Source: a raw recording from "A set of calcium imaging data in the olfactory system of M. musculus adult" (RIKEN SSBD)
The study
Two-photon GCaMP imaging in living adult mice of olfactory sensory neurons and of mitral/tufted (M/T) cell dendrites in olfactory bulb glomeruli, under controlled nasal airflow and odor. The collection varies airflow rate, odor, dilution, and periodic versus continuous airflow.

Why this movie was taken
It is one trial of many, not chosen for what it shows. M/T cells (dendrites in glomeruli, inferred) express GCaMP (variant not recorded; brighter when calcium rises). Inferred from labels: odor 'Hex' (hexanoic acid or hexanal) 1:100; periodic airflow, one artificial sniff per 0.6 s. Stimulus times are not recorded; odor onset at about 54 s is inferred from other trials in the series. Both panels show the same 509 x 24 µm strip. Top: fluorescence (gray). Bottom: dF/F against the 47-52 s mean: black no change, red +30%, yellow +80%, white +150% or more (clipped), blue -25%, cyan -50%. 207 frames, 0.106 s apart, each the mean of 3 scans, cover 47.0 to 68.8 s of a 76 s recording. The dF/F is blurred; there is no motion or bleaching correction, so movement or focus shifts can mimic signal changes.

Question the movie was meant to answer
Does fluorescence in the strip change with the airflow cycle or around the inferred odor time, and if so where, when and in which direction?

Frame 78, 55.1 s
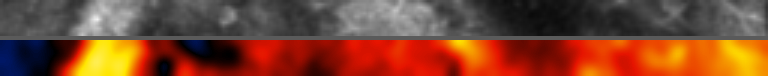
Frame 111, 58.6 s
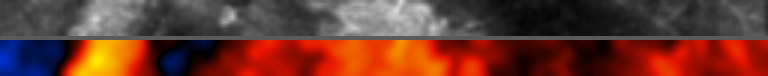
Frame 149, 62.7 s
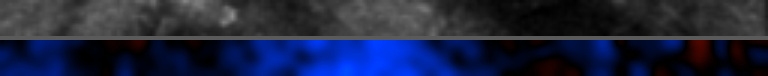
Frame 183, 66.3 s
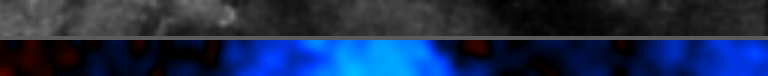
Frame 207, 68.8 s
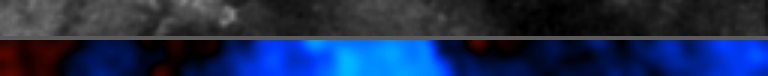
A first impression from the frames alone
After the odor, the central glomerulus peaks nearly half a sniff cycle late while its neighbours keep their phase. Seen (earlier frame-by-frame notes): from about 61 s the shrinking central peaks come about 0.25-0.3 s later in the 0.6 s cycle than before or during odor. The second territory keeps its old phase, so a shift of the airflow clock is unlikely. Established: glomeruli can follow airflow, and mitral/tufted phase depends on sensory latency and inhibition. Inference: as early sensory drive adapts, a later component may remain, such as rebound from inhibition, input from surrounding tissue, or odor arriving on the opposite airflow phase. A phase jump on the way to silence is not predicted by simple loss of drive. Only about four cycles show it, and the interval between frames is 0.106 s.

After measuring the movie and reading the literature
Smell-map unit flips its rhythm after odor ends
In one recording of a mouse's olfactory bulb, the brightest smell-processing unit pulsed about half an airflow cycle out of step for six cycles after the inferred end of an odor and then went nearly quiet, while two nearby units kept their timing; why is untested.

The tests that would settle the cause could not be run: repeat trials, flow and valve traces, sensory-axon imaging and blocking inhibition. What follows is one trial in one field, with odor times inferred.

Each glomerulus gathers input from one kind of olfactory receptor, and the timing of its output within a sniff is thought to carry information. The central glomerulus pulses with every 0.6 s air pulse before odor and keeps that timing, within 0.03 s, during it. The first reader saw its peaks slip late afterwards. That is correct: after a transitional cycle at 60.6 s, 6 of 6 cycles lag by 0.27-0.31 s, about half a cycle, against a pre-odor scatter of 0.005 s. All 29 of its 29 pixel columns agree. Neighbours A and B keep phase, so the airflow clock did not jump.

The centre is not alone. Its flank C1 and a cell-body region also flip at odor end. The right-hand territory H differs from its pre-odor phase by half a cycle but moves only 0.13 s from its odor phase, so it does not count as a flip. That leaves 3 of 6 well-measured regions.

Image displacement, neighbouring light and detrending do not explain it. Averaging three scans removes about 5% of such a rhythm and cannot reverse it in selected regions. The excerpt ends at 68.8 s, so recovery is unseen.

The only other movie, same field under continuous air, has no rhythm after odor. This suggests that the late pulses need pulsed air. Fluorescence under pulsed air is below the continuous trial in 4 of 4 frames just after odor end, then above it in 29 of 29, troughs included. Inhibition carving a shared decay is therefore not enough.

My favoured but untested explanation is a circuit change: early drive is lost, leaving excitation that peaks off-beat through early inhibition or an unmasked late component (about 50%). Residual odor arriving late is the main rival (about 30%). It explains the slow decay, but a constant lag during a tenfold fall in amplitude, and the cell-body region pulsing off-beat to 68.8 s, fit it less well. A changed airflow waveform remains possible (about 14%).

The nearest paper I opened, PMC5179112, shows sensory input shifting M/T phase and models that as inhibition. What I did not find is a half-cycle switch at odor end lasting several cycles. PMC8059884 finds little evidence for lateral inhibition and weighs against my account. The likely source paper, Iwata 2017, could not be read and may already plot this.

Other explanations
1. Residual odor cleared slowly under intermittent flow and arriving late or off-beat. For: slower decay under periodic air, 29 of 29 frames above continuous. Against: lag constant over 6 of 6 cycles while amplitude falls about tenfold, where concentration-dependent latency should drift; cell-body region pulses off-beat to 68.8 s without decay; B, odor-responsive on-beat, shows none. About 30%.
2. Changed airflow waveform or pressure step at valve closure. For: time-locked to inferred odor end. Against: A and B keep phase; no flow trace. About 14%.
3. Contamination by neighbours. Off-beat amplitude is largest inside the central glomerulus, and subtraction leaves +0.21 to +0.32 s. About 3%.
4. Motion, focus, detrending, averaging or excerpting. Lateral displacement negligible, true-zero test negative, averaging loss 5%; axial movement was not measured directly, but A and B keep phase. About 2%.
5. Airflow clock shift. A and B keep phase over the whole record. About 1%.

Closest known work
All opened as passages, not in full.
NEAREST: PMC5179112. M/T cells burst with respiration and are then inhibited; sensory input shifts M/T activity across the cycle, and models attribute the shift mainly to intraglomerular inhibition. Same: phase set by excitation plus inhibition. Left as new: a half-cycle switch at odor end, held for six imposed air cycles, in some territories and not others.
PMC6597857: artificial inhalation, two-photon; some M/T cells show inhalation-linked suppression even to clean air. No switch after odor in the passages read.
PMC8059884: some glutamate responses return slowly after offset; little evidence for suppression by lateral inhibition, which weighs against my inhibitory account.
PMC7378796: baseline sniff-locking of sensory and M/T calcium signals.
PMC6397952: OFF-like M/T responses to concentration decrements, as spike counts.
PMC4672005: latency depends on concentration and adaptation within odor.
PMC3610170: apparent offset responses from sniff bursts; flow is imposed here.
PMC10957668: review, mitral and tufted cells fire at different phases.
PMC3027679: flow rate reshapes responses; no offset phase shift found.

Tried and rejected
Airflow clock shift. Motion and duplicated frames. Neighbour contamination. Detrending bias, gamma and row sub-bands. Three-scan averaging. Free-running rebound (no ripple in 1 continuous-air trial). Gradual drift in the centre: lag within 0.03 s of zero through odor. Plain decay cut by inhibition (29 of 29 frames above continuous). My earlier wording that the right-hand H flips at odor end: withdrawn, it moves 0.13 s relative to its odor phase. Hex_15 and Hex_17 could not be opened; searches ran out at a check.

